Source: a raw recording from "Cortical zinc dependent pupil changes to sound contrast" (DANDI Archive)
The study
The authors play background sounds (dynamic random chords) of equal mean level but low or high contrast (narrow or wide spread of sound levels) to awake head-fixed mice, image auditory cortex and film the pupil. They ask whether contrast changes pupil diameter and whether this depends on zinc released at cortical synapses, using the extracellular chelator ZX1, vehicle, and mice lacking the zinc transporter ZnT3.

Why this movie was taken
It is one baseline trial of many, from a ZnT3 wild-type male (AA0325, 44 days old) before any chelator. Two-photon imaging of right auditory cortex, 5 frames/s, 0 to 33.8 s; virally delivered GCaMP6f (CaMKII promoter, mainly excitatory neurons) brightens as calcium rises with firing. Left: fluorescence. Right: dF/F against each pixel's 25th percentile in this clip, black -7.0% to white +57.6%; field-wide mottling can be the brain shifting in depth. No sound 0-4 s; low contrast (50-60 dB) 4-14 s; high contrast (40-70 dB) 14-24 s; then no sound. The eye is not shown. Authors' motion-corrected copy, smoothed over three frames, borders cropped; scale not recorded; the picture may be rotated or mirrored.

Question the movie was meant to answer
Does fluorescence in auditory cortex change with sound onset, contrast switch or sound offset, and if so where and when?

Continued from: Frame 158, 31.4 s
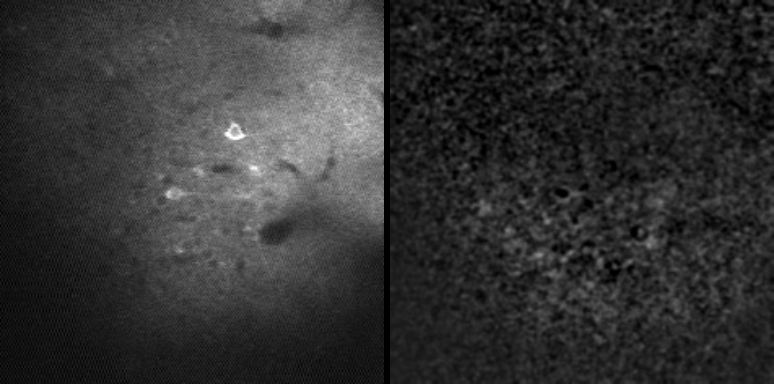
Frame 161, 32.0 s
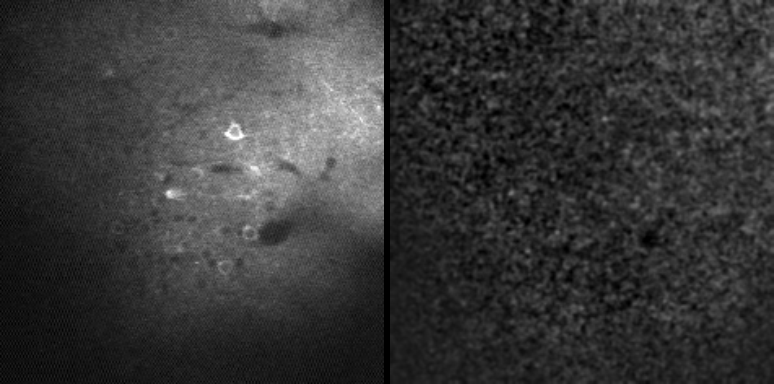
The brain is settling back toward its earlier imaging depth, and the cortical somata show no strong calcium event, but the neuropil lift has outlasted the loss of focus. The ring-shaped soma beside the presumed vessel, almost dissolved at 31.4 and 31.6 s, is a clear ring again by 31.8 s, as are another ring-shaped soma farther out and the dark nuclei around them. A resting cell cannot lose and regain its outline in under half a second through calcium, so this reversal strengthens the case for a depth shift at 31.4 s.

The mean lift, however, was highest at 31.8 s, about 5%, after the outlines had returned. It is now fading among the somata while reaching about 8% toward the fibre-rich edge. Depth alone therefore does not explain it, and neuropil activity linked to movement or arousal is a reasonable addition. One small spot among the somata has also been weakly raised since 31.8 s.

The return is probably not exact. Straight fibres near the field's edge have come into view, and the rim of the ring-shaped soma, where it faces the dark oval, has dropped below baseline, as a slightly different slice through that cell would. The bright soma is only slightly raised and the main ring cell is not, 8 s after sound offset.

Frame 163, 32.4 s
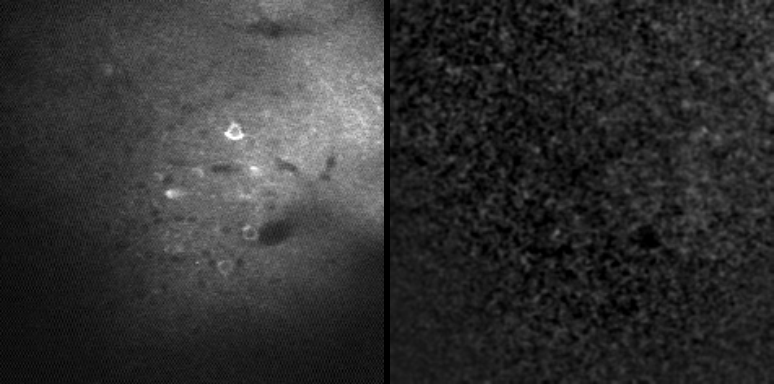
The cortical somata still show no strong calcium event, but the tissue has not settled, so my 32.0 s reading of a return to the earlier depth was premature. Over 0.4 s the neuropil among and below the somata slips to or just under its baseline, while the neuropil beyond the presumed vessel stays faintly lifted. The straight fibres near the edge and a faint ring-shaped soma farther out lose definition in the fluorescence. Opposite changes in neighbouring regions, together with lost outlines, fit a tilt or continuing depth shift better than neurons falling silent.

The below-baseline patch beside the dark oval has widened and now holds steady. It lies on the cytoplasmic rim of the ring-shaped soma, which does contain GCaMP6f, so falling calcium cannot be ruled out by position. But the same rim brightened when the outline dissolved at 31.4 s and darkened as the ring came back, so a changing slice through the cell is likelier. The oval itself does not darken or visibly widen, so there is no sign of vessel dilation.

The small spot among the somata remains weakly raised, about 14% above its surroundings, which could be a brief event in one process or a fibre in focus. The bright soma and main ring cell stay nearly flat.

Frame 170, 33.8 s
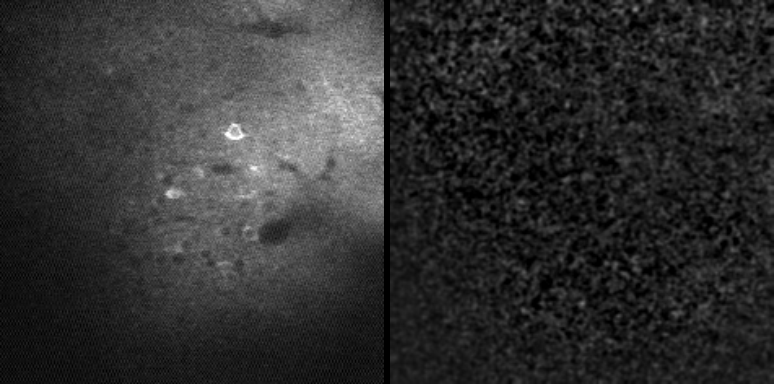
The cortical neurons end the trial in silence with no new strong calcium event, nearly 10 s after sound offset. The weak spot among the somata was gone by about 33.0 s, having lasted roughly a second, so it was not sustained firing, and the bright soma and main ring cell stay flat. The faint neuropil lift beyond the presumed vessel has largely faded. The darkened rim of the ring-shaped soma beside the dark oval recovered between 33.0 and 33.4 s, as the same slice of that cell returned to focus. The ring-shaped soma farther out blurs by 33.8 s as nearby dark nuclei stay distinct, so the tissue has still not fully settled. The pupil record for these last two seconds is the largest of the trial, about 119% of its pre-sound size, which fits a movement or arousal event rather than sound. The final frame's coarser grain probably reflects less smoothing at the clip's end, not firing.

Across this trial, strong signals were local and also arose in silence. Small neuropil lifts of a few per cent coincided with sound onset, contrast switch and offset, but similar lifts occurred at other times. Only repeated trials can decide whether they are responses, and zinc's role needs the chelator and knockout comparisons.

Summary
In auditory cortex, sound-driven thalamic input and recurrent connections make excitatory neurons fire. Calcium then enters and GCaMP6f brightens, fading as calcium is cleared. In this trial the largest neuropil lift, about 12% on average, came at 0.4 s in silence. Later lifts were mostly 2-6%, and strong signals came from few elements. In silence, a bright soma and the elongated element beside it were raised from about 0.4 s, surged at 1.6-2.2 s, stayed high to 2.8 s and had nearly cleared by 4.2 s, fitting a spontaneous burst. A process beside the ring cell was strongly raised at 4.2-4.6 s, just after sound onset. One small neuron became active at 12.4 s, during low contrast, fell after 13.6 s, rose again by 15.2 s and waxed and waned until 23.8 s, then decayed smoothly after sound offset. A second bright soma had a separate brief event at 19.2-20.0 s. Brief local signals returned at 28.0-29.6 s. Cell outlines dissolved and returned at 31.4-31.8 s, showing that the tissue moved in depth. Smaller shifts probably shaped many thin-process signals, but outlines around the small neuron were stable.

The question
The movie answers partly. The neuropil rose across the field at onset (about 1% at 3.6 s to 4.5% at 4.2 s, gone by about 5.6 s), by 1-2% at the switch (14.0-14.4 s), and from about 3% to 5% at offset (24.0-24.2 s). Lifts as large occurred without any transition, so this trial alone cannot prove responses. Three of five other mice's trials also rise at onset and all five at offset, which makes brief transition responses, or sound-triggered movement, more likely. Local candidates are the process beside the ring cell at onset, though it had flickered at 2.6 s, and a spot and straight process near the small neuron at 14.0-14.2 s. The small neuron's decay from 24.0 s fits an end of firing at offset. The field stayed about 3-6% up from 12.4 to 24.4 s, but that began before the switch, so it is not a contrast effect. This movie cannot test zinc's role.

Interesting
1. The bright soma and its elongated neighbour surged and fell together in silence (1.6-4.2 s). They could be one neuron and its dendrite, or two coupled cells. I am fairly confident of a calcium event, unsure of the link. A z-stack and repeated-trial correlations would test it.

2. The small neuron's signal fell with a time constant near 0.5 s, starting at sound offset, while neighbouring nuclei kept their outlines. Sound or arousal may have sustained its firing. Confidence in calcium clearance is fairly high, in a sound link low, because the cell began and paused in mid-sound. Repeated trials with a calcium-independent second fluorophore would test both.

3. Outlines dissolved at 31.4 s, yet the neuropil lift peaked at 31.8 s after they had returned, and the recorded pupil was largest, 119%, in the last two seconds. The mouse may have moved and become aroused, adding true neuropil activity. Tissue movement is nearly certain; the activity is a guess. Aligning image-shift estimates with face, pupil and locomotion records across trials would test it.

